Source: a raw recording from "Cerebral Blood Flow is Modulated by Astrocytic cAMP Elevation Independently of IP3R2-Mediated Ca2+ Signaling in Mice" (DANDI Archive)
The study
Astrocytes wrap the brain's blood vessels. The authors ask whether raising cAMP in mouse cortical astrocytes changes vessel diameter, and whether this needs calcium release through IP3R2. They use bPAC, a bacterial enzyme that makes cAMP under blue light, delivered to astrocytes by AAV.

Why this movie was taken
It is one of many recordings, a control for the bPAC mice: male C57BL/6j, about 10 weeks, ketamine-xylazine anaesthesia. What the control received instead of bPAC is not stated. Somatosensory cortex is viewed from above by one-photon macroscope at 5 Hz. Albumin-mScarlet labels plasma, so surface vessels are bright. Left: fluorescence. Right: smoothed change from the first 18 s, black -5% to white +5%, mid-grey none. Lines along both walls of a vessel, bright or dark, mean widening or narrowing; one bright and one dark wall means movement. Slow, even vessel brightening can come from background bleaching. A 25 ms blue pulse is expected at about 19 s but is not stored or clearly visible in this file. The clip is an excerpt, 0 to 119.2 s, four raw frames averaged per frame (0.8 s); sideways shifts were corrected and broad brightness changes divided out. Scale not recorded; the view may be rotated or mirrored.

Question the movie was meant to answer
Without bPAC, does vessel diameter or brightness change around and after the light pulse?

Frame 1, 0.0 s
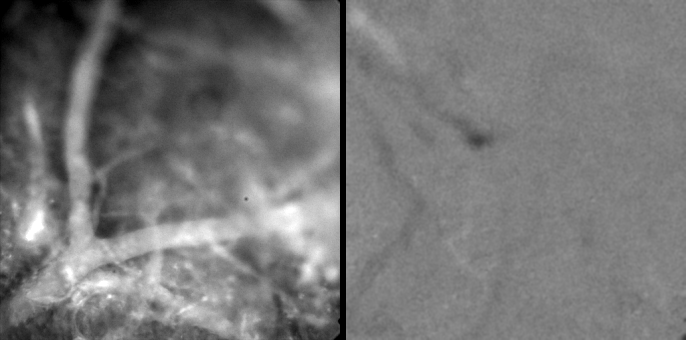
The surface vessels of the mouse somatosensory cortex carry plasma labelled by albumin-mScarlet: two wide trunks meet at a junction, the first flanked by a narrower curved vessel, the second crossed by thinner branches. The label fills the lumen, so it shows diameter without showing the wall or distinguishing artery from vein. In arteries and arterioles, smooth muscle sets diameter. Astrocytes border the brain side of pial vessels and wrap penetrating arterioles and capillaries with endfeet, from which they can release signals that relax or contract mural cells. The study asks whether raising astrocytic cAMP engages this control. This animal lacks bPAC, so the coming blue pulse should not make cAMP through that enzyme; any vessel change would have to come from light itself, spontaneous vasomotion or the recording.

The vessels are now at baseline, about 19 s before the expected pulse, under ketamine-xylazine. The change map is nearly flat along both trunks, with no paired lines on their walls, so neither trunk's diameter differs visibly from its early average. Fainter signals follow narrower courses: a dark band matches the curved vessel beside the first trunk, another leads into a compact dark spot, and a pale streak lies in the dim tissue beyond. The plasma signal in some narrow vessels therefore probably differs from its average while the trunks are steady.

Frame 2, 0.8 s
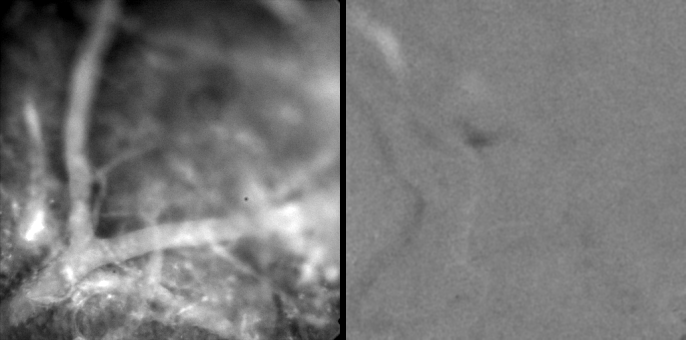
A pale stretch, probably plasma-rich blood, advances along a narrow course in the dim tissue beside the first trunk, moving about one and a half trunk widths in 0.8 s while keeping its form. The dark band leading to the compact spot has largely faded, the spot persists, and the curved vessel beside the first trunk stays slightly dark. These signals follow narrow courses rather than the trunk walls, so they fit changing content in small vessels better than vasomotion of the trunks, although a passing focus change or pulsation cannot be excluded from two time points.

The two trunks hold their baseline calibre: neither develops a matching pair of bright or dark lines along its walls, so the smooth muscle shows no visible net contraction or relaxation over this 0.8 s. All this precedes the expected pulse, so it belongs to this animal's baseline variability.

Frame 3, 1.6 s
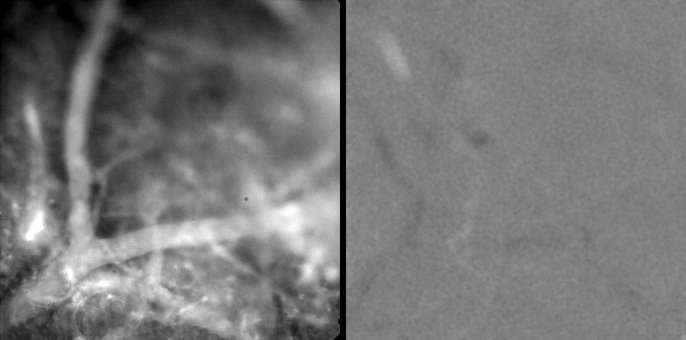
The pale stretch beside the first trunk moves on again, so that in 1.6 s it has travelled about three trunk widths along one narrow course. Material drifting freely should not keep to such a course; a plasma-rich stretch carried through a small vessel would, and pulsation sampled at intervals could imitate it.

The compact dark spot beside the thin branch weakens and becomes rounder, and the curved vessel beside the first trunk is a little less dark near its bend. Partial recovery within a second makes sustained constriction of the thin branch less likely.

The two trunks keep their baseline calibre: neither gains matching lines along both walls, so smooth muscle shows no visible net change in tone. A weak dark patch along part of the second trunk has no partner on the opposite wall and is too faint to read as contraction. All this remains pre-pulse variability.

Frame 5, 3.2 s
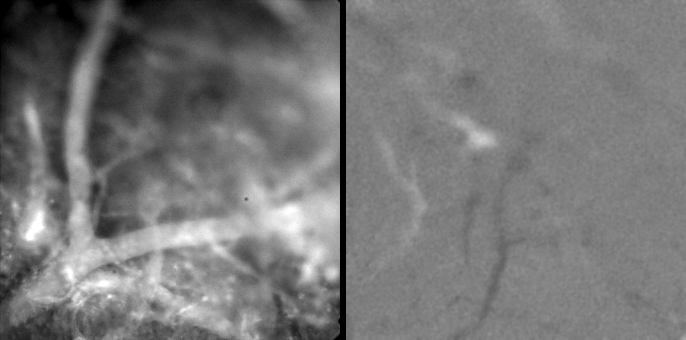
Plasma signal appears to be fluctuating inside narrow, fixed channels, while the two trunks keep their baseline calibre and show no matching lines along both walls. The compact spot near the thin branch was dark at 1.6 s, turns faintly pale and then bright by 3.2 s, with a tail leading into it. The curved vessel that runs beside the first trunk and overlaps one wall at its bend switches from dark to pale, and slender paths crossing the second trunk, partly pale before, become dark, one forming a fork.

Reversal along the same paths argues for vessels as the source. They are probably thin vessels, perhaps meningeal ones above the cortex, since some cross the trunks. Red cells exclude a plasma label and appear as dark shadows in it (PMC6716780), so a passing plasma-rich stretch would brighten a vessel and a red-cell-rich one darken it. Small pulsations or focus shifts remain possible. Because this precedes the blue pulse, such fluctuation needs neither light nor bPAC.

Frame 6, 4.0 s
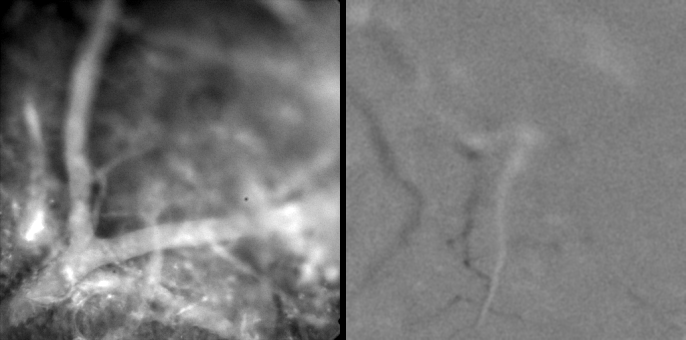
Blood in the thin vessels keeps changing its plasma content from one 0.8 s step to the next, and neighbouring vessels do so out of step. The curved vessel beside the first trunk reverses from pale to dark, while the long forked channel crossing the second trunk goes from dark to pale. Its slender neighbour stays dark and sharpens, with fine side branches now visible. The long channel matches a thin vessel in the plasma image, which strengthens the vessel reading. A shared focus or illumination shift should not drive adjacent channels in opposite directions.

Each channel changes across its full width and reverses within about a second, probably too fast for smooth muscle to contract and relax. Passing plasma-rich and red-cell-rich stretches fit better, as would pulsation reaching the vessels at different phases, and neither can be separated at this frame rate. The bright spot shrinks to a weak pale-and-dark pair, so it was transient. Neither trunk shows paired wall lines, and the pulse is still about 15 s away.

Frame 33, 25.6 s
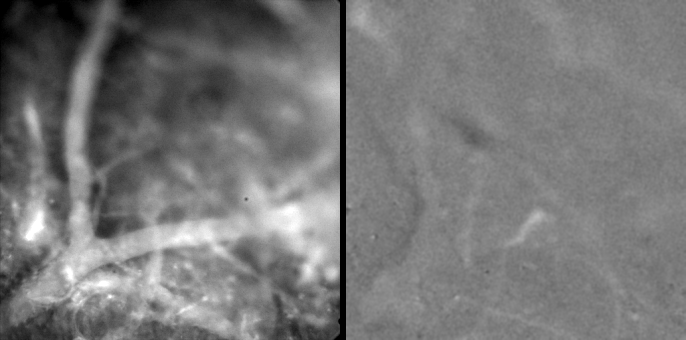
The narrow vessels share a slow rhythm that runs straight through the time of the expected blue pulse, so nothing here points to a light response. The curved vessel beside the first trunk flashes bright at about 7, 11, 15, 20 and 23 s, roughly every 4 s on both sides of 19 s, and the compact spot brightens on most of the same beats. As the curved vessel flashes at 23.2 s, the slender channel and its neighbour go dark; at 24.8 s the long channel is pale and the slender one dark, repeating the arrangement seen at 4.0 s, and by 25.6 s both are weak. Linked flow between connected vessels would produce such fixed combinations, as would repeated pulsation. A short side branch crossing the second trunk keeps its own timing: dark at 22.4 and 24.0 s, it is now bright, probably as a plasma-rich stretch passes.

Neither trunk has developed matching lines along both walls, so its smooth muscle shows no visible sustained constriction or dilation. A faint pale band along part of the first trunk could reflect more plasma signal or background bleaching, and does not establish widening. A slower response remains possible.

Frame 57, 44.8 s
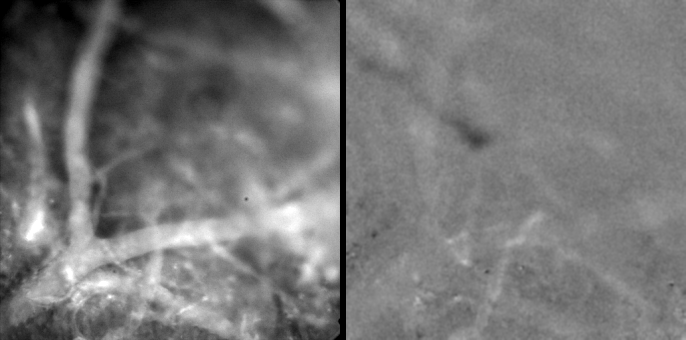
About 26 s after the expected pulse, the two trunks still hold their calibre: neither has matching lines along both walls, so the smooth muscle shows no visible sustained dilation or constriction. The faint dark edge on one wall of the first trunk, seen from 40.8 to 44.0 s, is one-sided and nearly gone at 44.8 s, which suggests slight displacement or a change in an overlapping vessel.

The curved vessel beside the first trunk falls nearly quiet from about 24 to 38 s, then flashes again at 38.4 to 39.2 s and 42.4 to 43.2 s, far segment before the segment past its bend. The compact spot fluctuates through the quiet spell, so plasma redistribution or pulsation continued elsewhere. The lull follows the pulse, but a single lull cannot be assigned to light. The short branch crossing the second trunk and its continuation are pale at 40.8 s, fade at 41.6 s and return at 44.8 s; the dark spot is also strong at 41.6 s without the pale branch, so their link is loose.

A small pale V on the second trunk near the junction, absent at 25.6 s, now persists with varying arms. It may be a fine overlying vessel carrying more plasma. Fixed specks nearby have darkened in place, probably by bleaching. Neither establishes a light response.

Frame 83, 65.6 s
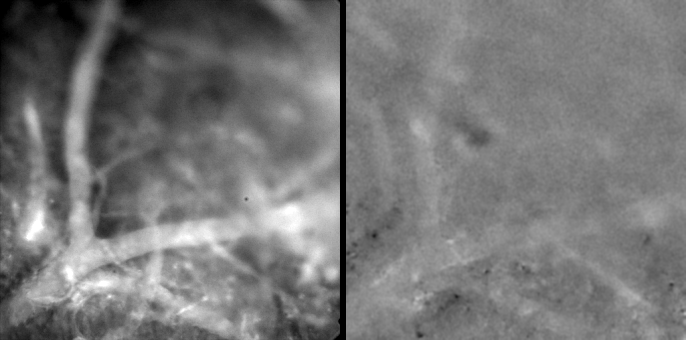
The curved vessel beside the first trunk resumes its bright flashes after a second quiet spell. It flashed at 46.4 to 47.2 s, stayed nearly flat from about 52 to 62 s, and now gives one of its strongest flashes. It brightens first on its segment farther from the junction (62.4 s), then along most of its visible course (63.2 s). By 64.0 s only the stretch past the bend, nearer the junction, remains bright, and by 64.8 s the signal has gone. This order suits a plasma-rich stretch carried by flow and argues against a focus shift. The direction stays uncertain, because a heartbeat just under the 5 Hz sampling rate would also produce a slow wave, with its apparent order reversed. Two channels crossing the second trunk darken together at 63.2 s, opposite to the curved vessel, and recover within 0.8 s.

About 46 s after the expected pulse, the trunks still lack matching wall lines, so no sustained smooth-muscle response is visible. The first trunk is slightly paler across its width, which fits background bleaching or more plasma signal rather than widening. A persistent dark patch in tissue beyond the second trunk suggests uneven fading.

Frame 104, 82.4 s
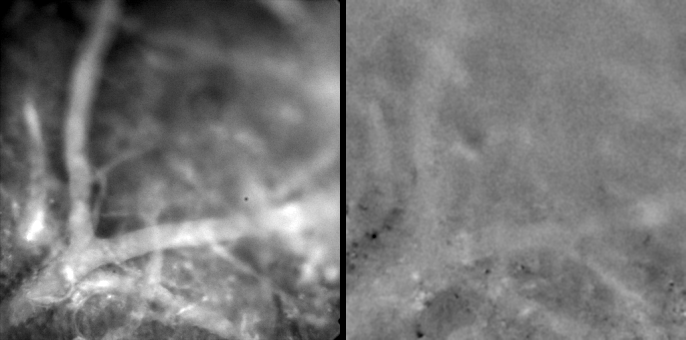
The curved vessel beside the first trunk is now flashing steadily, at about 66, 70, 74, 77 and 81 s, each time in the same order. In the latest, the segment farther from the junction brightens at 80.0 s, nearly the whole visible course at 80.8 s, and only the part past the bend at 81.6 s; by 82.4 s it has gone. So regular a train of flashes, every 3 to 4 s, suggests a driver such as slow flow oscillation, or a faster heartbeat or breathing rhythm seen through slow sampling. Uneven division of plasma and red cells at an upstream branch could add contrast, but would not by itself set a beat.

Other thin vessels keep opposite phase: a channel crossing the second trunk darkens at 80.8 s and recovers by 82.4 s. Near the compact dark spot, a pale line outlasts the spot's fading, so the two may be adjacent vessels rather than one shifting sideways.

About 63 s after the expected pulse, both trunks are slightly paler across their width, which fits bleaching of surrounding background. A faint dark edge on one wall of the first trunk has no partner, so sustained constriction or dilation is still not visible.

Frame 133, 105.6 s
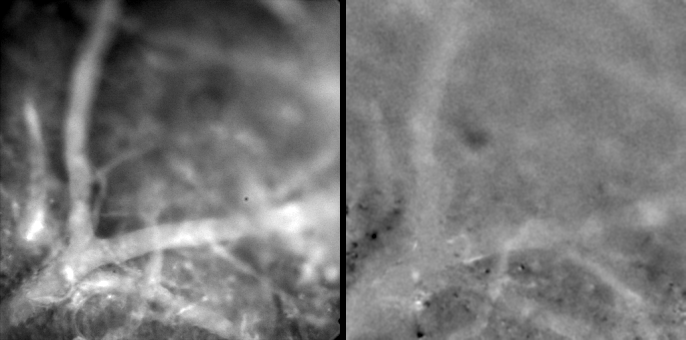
The curved vessel beside the first trunk goes on flashing, at about 85, 90, 95, 99 and 103 s, in one unchanging order. In the latest, its segment farther from the junction brightens at 103.2 s, the part past the bend and beyond the junction dominates at 104.0 s, and the signal is gone by 104.8 s. The constant order fits steady one-way flow or a steady phase lag along the vessel. Beside the compact dark spot, a pale patch at 103.2 s becomes an arc continuing into a channel that had been dark, while the spot stays dark. That supports neighbouring vessels with different plasma content. The spot itself stayed bright for an unusually long stretch, from about 89 to 91 s, earlier in this interval. The short branch crossing the second trunk brightens at 104.0 to 104.8 s and is fading by 105.6 s.

About 86 s after the expected pulse, both trunks remain slightly paler across their width, the first more clearly than at 82.4 s, without paired wall lines. Slow background bleaching probably explains this; a short bright line on one wall of the second trunk has no partner. Sustained smooth-muscle relaxation or constriction is still not visible.

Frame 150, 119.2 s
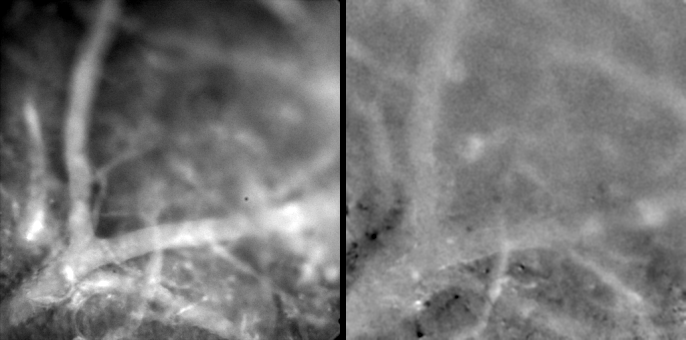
The curved vessel beside the first trunk flashes again, weakly near 107 s and clearly at 111 and 115 s, in the order it has kept throughout. At 115.2 s it is bright from its far segment through the bend, at 116.0 s mainly beyond the junction, and by 116.8 s the signal has gone. Flow with uneven plasma and red-cell content, or pulsation with a fixed phase lag, would each repeat this order. The compact spot is dark at 117.6 s and pale at 119.2 s, so it is probably a vessel loop whose content changes. The short branch crossing the second trunk brightens again.

About 100 s after the expected pulse, both trunks are still slightly paler across their width without paired wall lines. Their widths are within about 2% of baseline where no other vessel overlaps them, so slow background bleaching explains the paling better than dilation. In this animal, then, no sustained light-linked change in trunk diameter is visible, and the thin-vessel fluctuations were already present before the pulse. Small diameter changes, and changes in unresolved penetrating arterioles or capillaries, cannot be excluded.

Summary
Plasma-labelled blood fills two wide surface trunks, whose calibre would depend on mural-cell tone if they are arteries, and a set of narrower vessels, some probably meningeal. Without bPAC, the blue pulse should not raise astrocytic cAMP through that enzyme. From 0 to 119.2 s neither trunk shows matching wall lines, and fitted widths stay within about 2% of baseline where no other vessel overlaps. Both trunks pale slowly across their width, by about 0.2–0.4% at 25.6 s, 0.4–0.9% at 82.4 s and 0.6–1.3% near the end, probably through background bleaching.

The narrower vessels change constantly and many share one rhythm. A curved vessel beside the first trunk flashes more than 20 times, typically 3–5 s apart, from 3.2 to 115.2 s, with quiet spells at about 24–38 and 52–62 s. Each clear flash from 7.2 s onward brightens the far segment before the segment past the bend. The compact spot tends to brighten on the same beats, while two channels crossing the second trunk darken. I read this as flow of unevenly mixed plasma and red cells, or as pulsation seen through slow sampling.

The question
The movie answers partly. Trunk diameter shows no visible change around or after the expected pulse: the maps at 25.6, 82.4 and 119.2 s lack paired wall lines, and trunk widths at 26–40 s lie within about 1% of baseline. Vessel brightness does change. The trunks pale slowly, with an upward drift already present before 19 s; a rise of about 0.15% near 19 s is at the high end of ordinary fluctuation, and similar rises occur at other times. Whole-width paling also appears in other recordings of the study, with and without bPAC. The curved vessel flashes at 7.2, 11.2 and 15.2 s before the pulse and at 20.0 and 23.2 s after it, so its rhythm needs neither light nor bPAC, although light could still modify it. The pulse is not visible, this is one animal and its control treatment is unstated. Changes below about 2%, and responses in penetrating arterioles or capillaries, cannot be excluded.

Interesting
First, the shared rhythm lies near 0.26–0.29 Hz. It could be slow flow oscillation, or a heartbeat of about 4.7 Hz (283 per minute) folded down by 5 Hz sampling. Mice under ketamine-xylazine averaged 236 beats per minute and were kept within 200–300 in one study (PMC8222234), so that rate is plausible; folded breathing is another possibility. Confidence in the rhythm is high, in its cause low. Faster imaging with ECG and breathing records would separate them.

Second, the curved vessel repeats one brightening order, and pale and dark stretches beside the first trunk travel one way along a narrow course, about three trunk widths in 1.6 s at the start. Real flow would do this. A folded heartbeat would too, but with the apparent order reversed, so the direction is not secure. Red cells divide unevenly at branches in model networks (PMC7571285), which could supply the contrast. Confidence in flow is moderate for the travelling stretches and low to moderate for the curved vessel. Labelled red cells with fast line scans would test it, and two-photon depth imaging would show whether these vessels are meningeal.

Third, the curved vessel falls quiet about 5 s after the pulse and flashes more strongly after about 62 s. A second lull at 52–62 s, long after the pulse, makes a light effect less likely, and the spot keeps fluctuating through both. Drifting heart or breathing rate, or altered perfusion, could explain it; a light effect is only a guess. Repeated pulse and no-pulse trials would decide.

